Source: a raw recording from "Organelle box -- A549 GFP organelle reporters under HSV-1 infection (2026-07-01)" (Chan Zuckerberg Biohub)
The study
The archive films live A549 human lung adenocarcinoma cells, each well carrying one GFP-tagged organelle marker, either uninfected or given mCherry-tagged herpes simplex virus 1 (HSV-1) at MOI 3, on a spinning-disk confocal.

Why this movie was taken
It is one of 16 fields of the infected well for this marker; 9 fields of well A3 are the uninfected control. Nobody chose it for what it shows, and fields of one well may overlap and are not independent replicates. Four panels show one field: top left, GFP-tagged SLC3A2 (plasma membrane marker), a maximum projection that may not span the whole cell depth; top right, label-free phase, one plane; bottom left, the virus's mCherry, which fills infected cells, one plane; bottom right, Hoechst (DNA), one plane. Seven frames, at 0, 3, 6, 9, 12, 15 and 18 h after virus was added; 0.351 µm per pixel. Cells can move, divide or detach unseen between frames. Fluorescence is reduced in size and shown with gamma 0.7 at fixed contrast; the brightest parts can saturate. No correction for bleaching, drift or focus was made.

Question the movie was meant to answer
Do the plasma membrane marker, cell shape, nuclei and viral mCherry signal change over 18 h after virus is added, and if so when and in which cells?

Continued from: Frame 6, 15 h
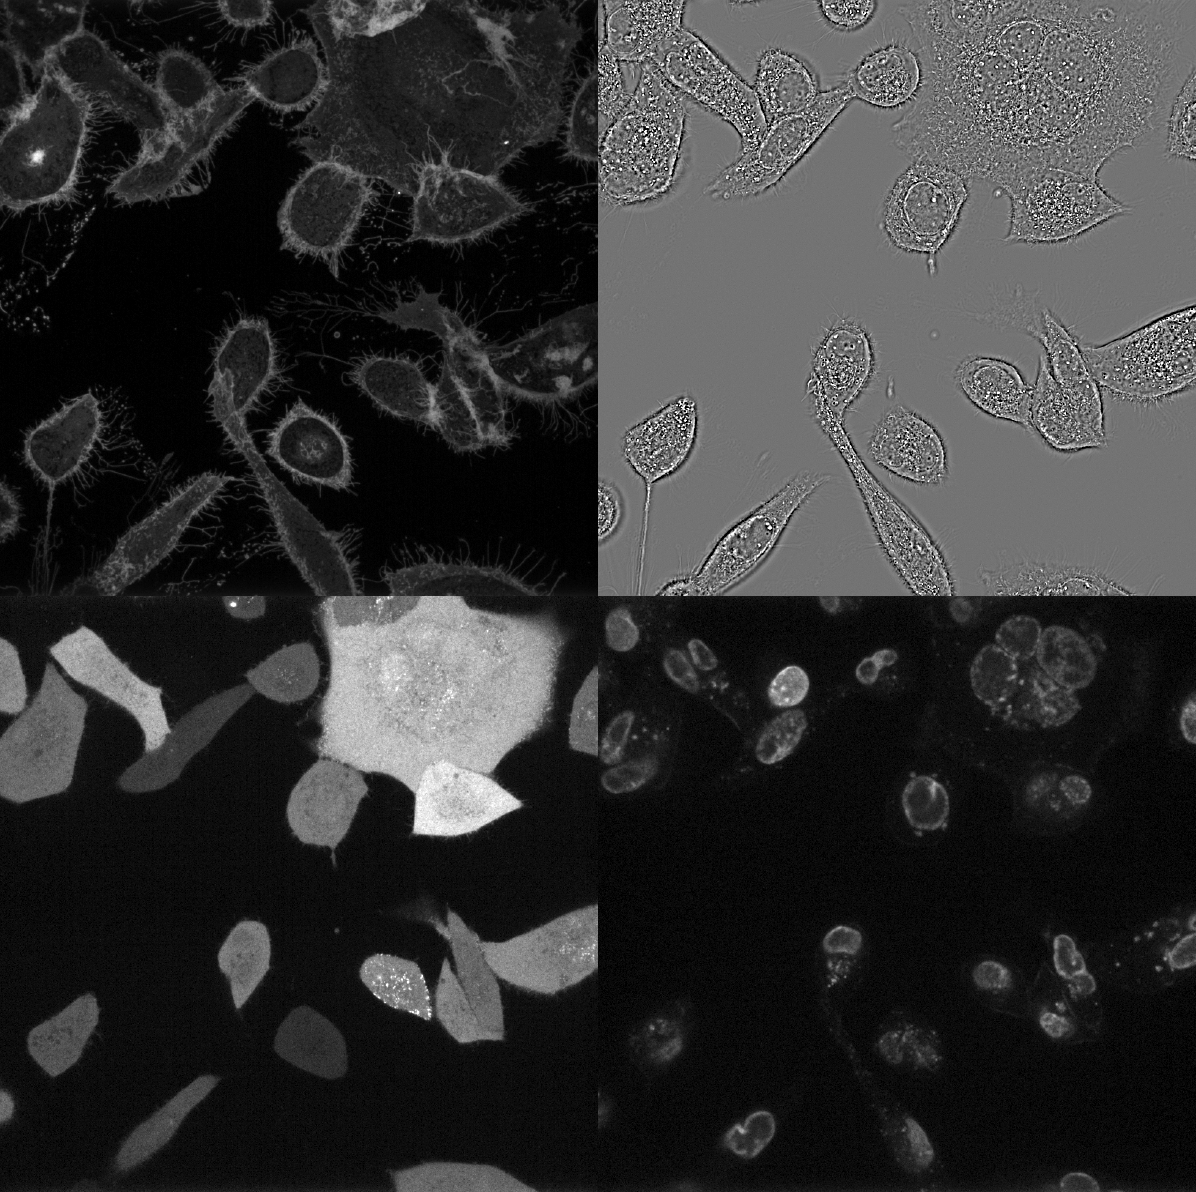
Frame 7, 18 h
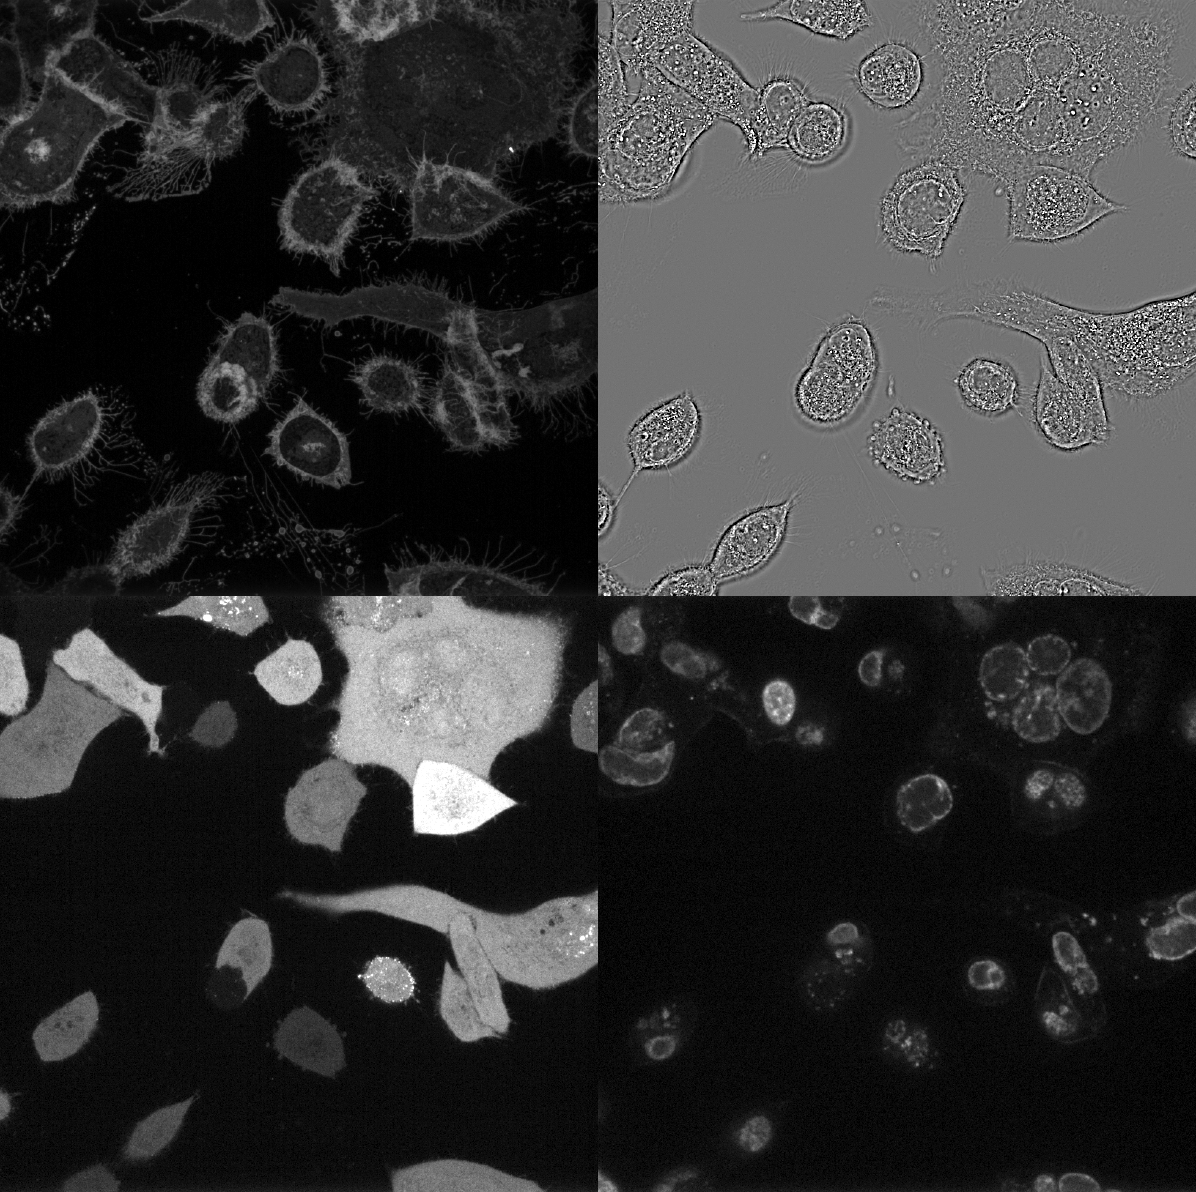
By 18 h viral expression is still climbing in some late expressers, while the giant cell's has levelled off, and shape remains uncoupled from it. The contracted cell beside the giant cell, dim at 15 h, now carries strong mCherry. The dim spindle cell that touched it has contracted without comparable brightening, leaving a fan of SLC3A2-lined retraction fibres. The bottom cell, still almost mCherry-negative, has also withdrawn, leaving fibres and beaded membrane vesicles, and rounded against its infected neighbour. The mCherry step between them argues against fusion. By contrast, the infected cell at the right edge has extended a long mCherry-filled process, so it retains protrusive cytoskeletal activity.

Nuclear remodelling is widespread but uneven. The giant cell's four visible nuclei, one of them from its former neighbour, are rim-stained; the bright cell against it has clumped chromatin. The long-blebbing cell has resumed blebbing, with scattered chromatin clumps and mCherry that has stopped rising, perhaps viral remodelling or early death. An mCherry-negative upper-left cell keeps filled chromatin. Retained mCherry argues against widespread lysis.

SLC3A2 signal per covered area is now less than half its starting value, a loss uninfected fields do not show.

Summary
HSV-1 expresses its genes and copies its genome in the nucleus while the host cell's adhesions, cortex and membrane are reorganised. At 0 h these A549 cells were spread and touching, lacked detectable mCherry and had mostly textured chromatin. By 3 h two cells had rounded. By 6 h many had contracted, leaving SLC3A2-lined retraction fibres; faint mCherry appeared in a few, including the multinucleate giant cell. By 9 h mCherry had spread to many cells, and the giant cell had probably fused with a neighbour whose nucleus then joined its cluster. A left-edge pair probably fused by 12 h, while several touching infected cells stayed separate. Expression rose unevenly to 18 h, with late expressers joining, while cells elongated, re-rounded or extended processes. Hoechst-bright rims and pale interiors became common from 12 h, and clumped chromatin was evident in some by 15–18 h, consistent with replication compartments displacing host chromatin. Retained mCherry argues against widespread lysis.

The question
Largely yes. Cell shape changed first (3–6 h), in cells that later expressed mCherry and in some still lacking clear signal at 18 h. Covered area fell from about 75% to 55% by 6 h and 49% by 18 h; two other infected fields also contracted, whereas three uninfected fields kept spreading to 93–100%. The contraction therefore belongs to the infected well, though one well per condition cannot exclude a well effect or say whether viral gene expression is needed. mCherry was first detectable at 6 h and widespread by 9 h, and stayed absent from the control fields. SLC3A2 shifted from contacts to fibres, folds and internal-looking patches, and its signal per covered area fell by 56–62% in the infected fields against −17 to +13% in controls. Bleaching alone cannot explain this; reduced synthesis, removal, or tall cells exceeding the projection could. Branching folds at 3 h also occur without virus. Nuclear remodelling was tentative at 9 h and clear in many positive cells at 12–18 h, while one negative upper-left cell kept filled chromatin; Hoechst dimming alone is no viral sign, because control nuclei dim too. Three-hour gaps blur onset and cell identity.

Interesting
1. Contraction can precede mCherry and reverse: a small round cell near the giant cell re-spread by 12 h, and the bottom cell contracted at 9 h, re-spread at 12 h and withdrew again by 18 h. The reversal is clear; its cause is uncertain. Compare UV-inactivated virus, filming every few minutes with an actin reporter.

2. The giant cell gained a nucleus and territory from an mCherry-negative neighbour between 6 and 9 h. Fusion is likely; overlap is not fully excluded. Viral glycoproteins are the likely cause, although this cell was already multinucleate. Test by mixing cells with two cytoplasmic dyes and by filming z-stacks.

3. mCherry puncta accumulated in one cell from 9 h, and that cell was small and contracted by 18 h; other cells also held puncta. They could be lysosomal or autophagic mCherry, which resists degradation, or aggregates. The increase is clear; its identity is not. Test with LysoTracker, LC3 and bafilomycin.

4. SLC3A2-lined fibres fragmented into beads that persisted for hours after cells withdrew. They may be migrasome-like remnants, and might carry virus to neighbours. Persistence is fairly certain; viral cargo is speculation. Test with tetraspanin-4 labelling, capsid imaging, and comparison with uninfected remnants.

